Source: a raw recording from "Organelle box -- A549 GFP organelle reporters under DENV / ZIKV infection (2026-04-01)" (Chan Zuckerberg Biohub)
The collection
Live A549 human lung adenocarcinoma cells, each well carrying one GFP-tagged organelle marker (SEC61B, TOMM20, EEA1 or CLTA), were imaged in 3D every 6 hours on a spinning-disk confocal, uninfected or with Dengue or Zika virus, in two replicate wells per condition. It allows organelle appearance to be compared between conditions over time.
This movie: one field of well D5, Zika virus condition; nobody chose it for what it shows. Left: GFP-tagged CLTA, a marker for clathrin-coated vesicles, as a maximum projection that may not span the whole cell depth, shown with gamma 0.7 and fixed contrast; the brightest parts can saturate. Right: label-free phase, one plane, reconstructed from brightfield. Scale 0.352 µm per pixel. There are only 4 frames, at 0, 6, 12 and 18 h after the first; filming began an unspecified few hours after virus was added, and the dose is not given. No channel reports which cells are infected. Cells can move, divide or detach unseen between frames. No correction for bleaching, drift or focus was added. Fields of one well may overlap and are not independent replicates.

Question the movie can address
Do the distribution or brightness of the CLTA signal, or the shape and number of the cells, change over 18 h in the Zika virus condition, and would any change differ from uninfected wells?

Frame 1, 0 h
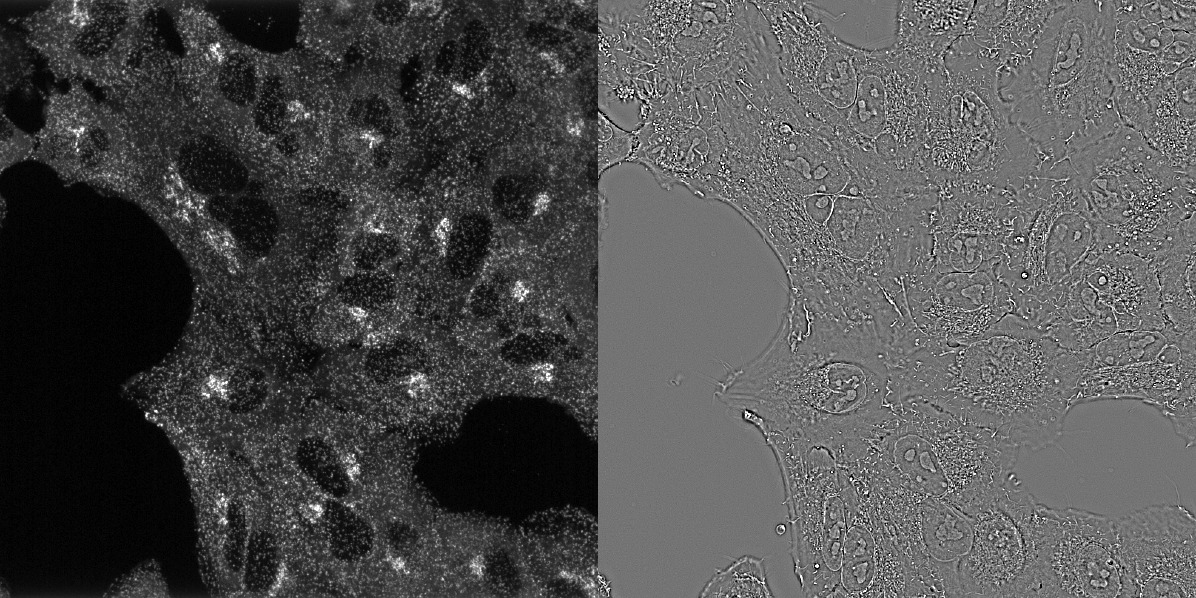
These A549 lung carcinoma cells use clathrin to bend membrane into transport vesicles. Triskelia of heavy and light chains, including the GFP-tagged CLTA, assemble into coats at the plasma membrane for endocytosis, and at the trans-Golgi network (TGN) and endosomes for sorting, then disassemble back into a cytosolic pool. That division of labour shows here: fine CLTA puncta, probably mostly coated pits and vesicles, dot every cell, and most cells also hold a dense cluster beside the nucleus, where the TGN and nearby endosomes usually sit. Diffuse signal between puncta fits unassembled CLTA plus unresolved structures. Nuclei exclude CLTA; puncta over them probably lie above or below in the projection.

In other work, Zika virus enters largely by clathrin-mediated endocytosis, replicates on remodelled ER and leaves through the Golgi. Because filming began hours after virus addition, the series mainly probes later consequences for clathrin traffic and cell survival.

The cells now look healthy: flat, joined in a sheet with open gaps, with clear nucleoli in phase and no widespread rounding. One cell at the free edge extends a pointed, adherent protrusion, its juxtanuclear CLTA cluster facing the gap. Nothing identifies infected cells, and an early infection could look just like this.

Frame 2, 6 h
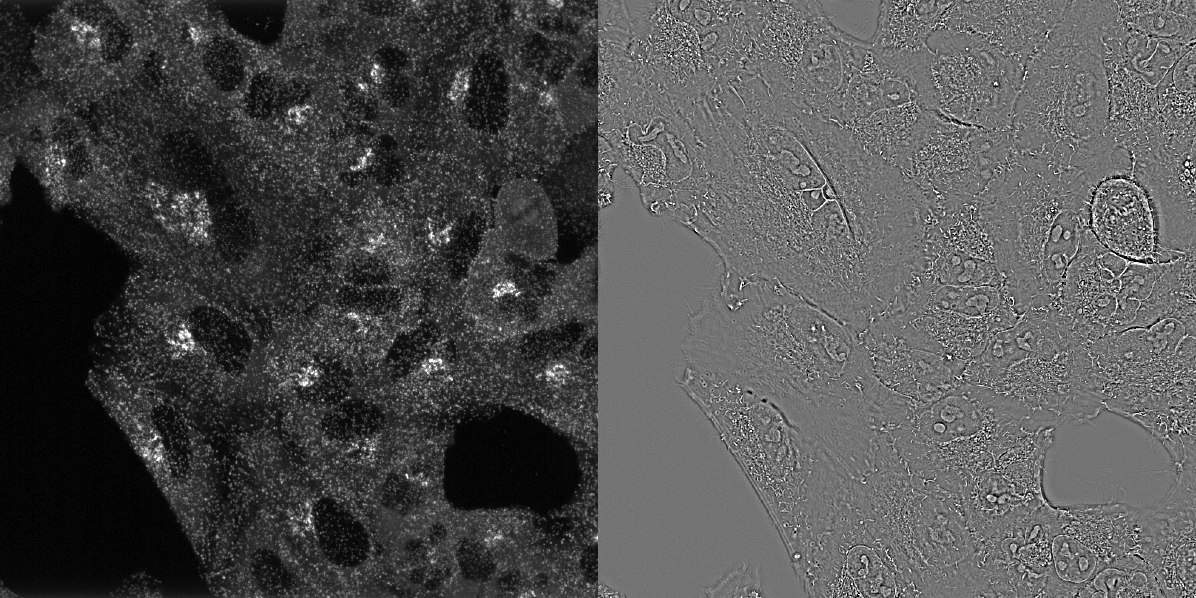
The sheet is still spreading and migrating: its free edge has advanced into the large gap, whose visible area falls from about 8,050 to 5,770 µm², and cells have closed around the smaller gap from more than one side, so a simple field shift cannot explain it. This probably reflects actin-driven protrusion and adhesion turnover, with one edge cell now stretched along the boundary. Most cells keep dispersed CLTA puncta and a juxtanuclear cluster, so the overall layout of clathrin coats survives despite the rearrangement.

One cell has rounded up beside a newly exposed strip of substrate and is very probably in metaphase. Its CLTA has no juxtanuclear cluster and outlines no interphase nucleus. Instead a CLTA-poor band about 2 µm wide, probably the aligned chromosomes, lies between two zones roughly a quarter brighter than the surrounding cytoplasm. That pattern fits a spindle: in other work GFP-tagged CLTA sits on the mitotic spindle as well as in cytoplasm and coated pits [PMC7875487], where clathrin helps crosslink kinetochore microtubules. Injury or detachment would not readily produce this symmetry, though no DNA marker confirms it.

Nothing here is specific to Zika: uninfected A549 cells also migrate and divide.

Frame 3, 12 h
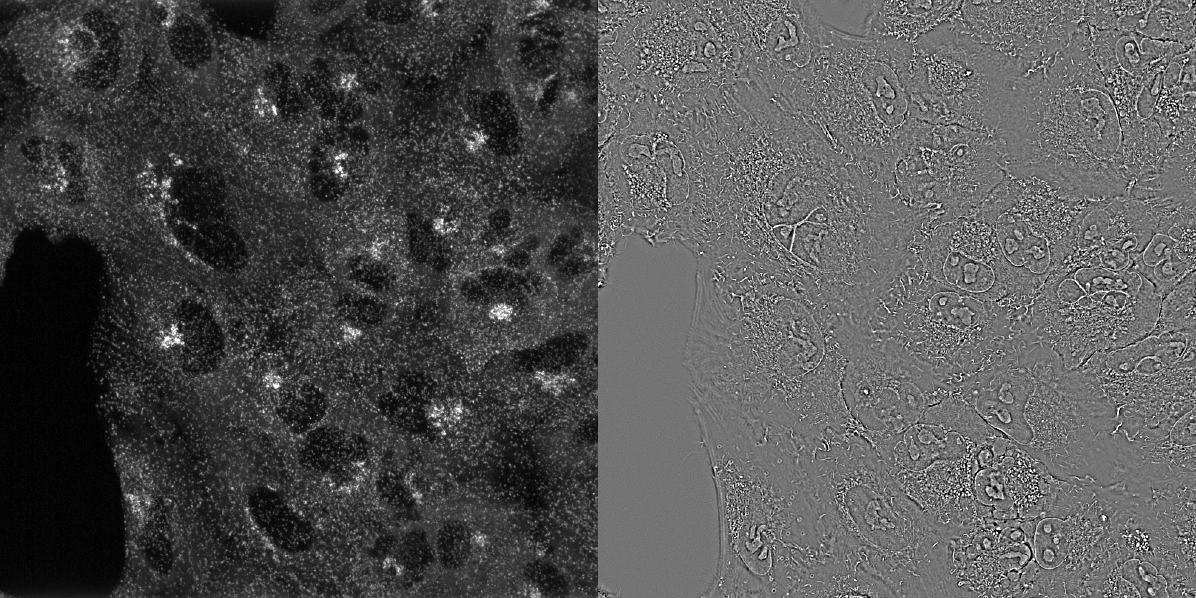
The sheet has finished closing the small gap, and its cells are spreading further into the large one. Neighbours now cover the former hole with a flat layer that is smooth in phase and carries sparse CLTA puncta, as expected of thin lamellae with little cytoplasm. At the large gap the lower and upper edges have advanced, while the pointed middle stretch has barely moved or slightly receded. The boundary is therefore straighter, perhaps because edge tension and local protrusion even it out.

The rounded cell is gone. Flat cells fill its place, including a pair of smallish nuclei that could be its daughters, which favours mitosis, though six unseen hours prevent tracing them.

Clathrin organisation looks unchanged: puncta and juxtanuclear clusters persist. Some clusters are tighter and others looser, without a field-wide trend, so there is no sign of general TGN/endosomal clathrin loss. No widespread rounding or cell loss appears, but infection remains unresolved.

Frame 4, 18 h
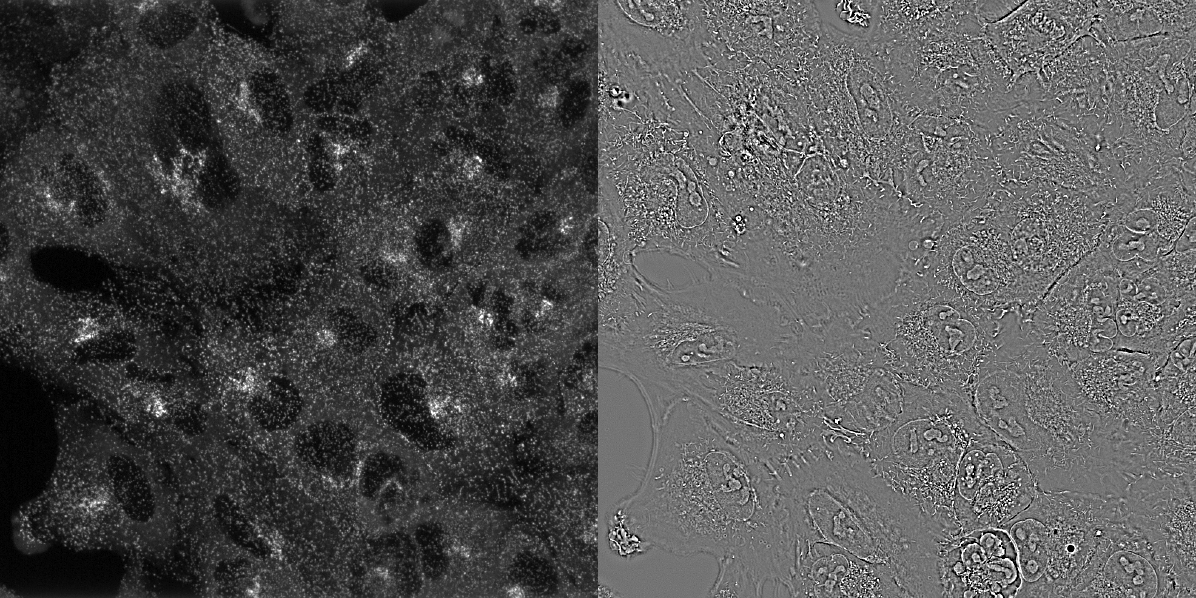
The sheet has advanced sharply into the large gap, splitting it into a smooth oval hole of about 250 µm² and a larger remainder of about 1,270 µm² still open at the field border. A bridge of cells now crosses former bare substrate, and a well-spread cell occupies the lower edge. Nuclei near the edge appear to have shifted further than those behind, which favours migration led by edge cells over a field shift. The middle stretch that had stalled has moved too, by roughly 15 to 20 µm, so protrusion probably overcame whatever held it. The rounded outlines of the remaining gaps suggest tension along their margins.

CLTA puncta persist and most cells keep a juxtanuclear cluster. The brightest clusters have dimmed by about a tenth since 12 h; clusters also dim over the series in uninfected wells, so this is no sign of a Zika effect.

Compact granular bodies are now more numerous in phase. One at the gap margin carries CLTA puncta and a smooth bulge of diffuse CLTA, like a membrane bleb, and one crowded cell near the lower border has drawn up behind a thick phase edge. These may be dying or detaching cells or fragments, but granular bodies and vacuolated cells also occur in uninfected wells, so they cannot be attributed to Zika. Most cells remain flat and attached.

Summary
Clathrin light chain joins coats at the plasma membrane, TGN and endosomes, then returns to the cytosol. In these A549 cells, CLTA marks dispersed puncta, probably mostly coated pits and vesicles, and a juxtanuclear cluster where the TGN and endosomes usually sit. At 0 h the cells form a flat sheet with open gaps. By 6 h the free edge has advanced, and one cell has rounded up, very probably in metaphase, with CLTA enriched on both sides of a chromosome-like band. By 12 h the smaller gap has closed and flat cells occupy the rounded cell's place. By 18 h cells have bridged the large gap, leaving a small oval hole and a larger remainder. Protrusion, adhesion turnover and edge tension probably drive this, though no forces or molecules were measured. Both CLTA pools persist throughout, while the cells holding them move and change shape. Compact granular bodies, possibly dying cells or fragments, are more numerous at 18 h, when most cells remain attached.

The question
CLTA keeps its basic distribution across all four frames. The brightest juxtanuclear clusters dim by about 22% over 18 h, but three uninfected fields lose 15 to 25%, so bleaching, focus or culture changes explain this as well as infection would; typical signal per cell area changes little. Cells clearly spread: open gaps fall from about 23% of the field to 3%. Uninfected fields also close their gaps (24 to 9%, 24 to 16% and 31 to 7%), so Zika has not visibly stopped migration. Net cell number is unclear because cells cross the field borders and divisions cannot be traced. Coarse, rough-textured patches in phase are more frequent at 18 h here and in two other Zika fields (12, 5 and 10) than in the three uninfected ones (5, 5 and 1), but the count includes ordinary granular cytoplasm and the fields are few, so this is only a hint. In other work, Zika-infected A549 cells begin to round at about 24 h after infection and have detached by about 60 h [PMC9431523], so this movie may end too early to show the main damage. No clear Zika-specific change is visible, and infected cells are unmarked.

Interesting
1. Near the upper free edge, one large cell holds two large nuclear compartments and at least one smaller one, divided by the same Y-shaped boundaries in phase in all four frames, beside a broad CLTA cluster. It is probably multinucleate or deeply lobed, through failed cytokinesis or fusion, with a shared TGN region. Confidence is fairly high that these are not overlapping cells, since they travel together for 18 h. Paired and lobed nuclei also occur in uninfected wells, so Zika need not be the cause. Membrane, DNA and TGN labels would test it.

2. The rounded cell at 6 h shows CLTA enriched on either side of a dark band, as expected if clathrin has moved onto the spindle; in other work tagged CLTA localises there [PMC7875487]. I am confident of mitosis, less so of coat loss, because rounding blurs puncta. Minute-scale 3D imaging with DNA and tubulin markers and a transferrin uptake assay would test it.

3. Near the lower border, one cell beside an oval-nucleus neighbour appears to contain several rounded compartments from 6 h onward, and by 18 h it is compact with a thick phase edge. Several compartments hold nucleolus-like bodies and exclude CLTA, so lobed or fragmented nuclei are likelier than vacuoles. A neighbour's curved CLTA band at 18 h is probably a TGN cluster wrapped beside its lobed nucleus. Lobed nuclei are common in uninfected wells too; only the later compaction hints at damage, with low confidence. DNA, caspase and viral-antigen staining would separate the possibilities.

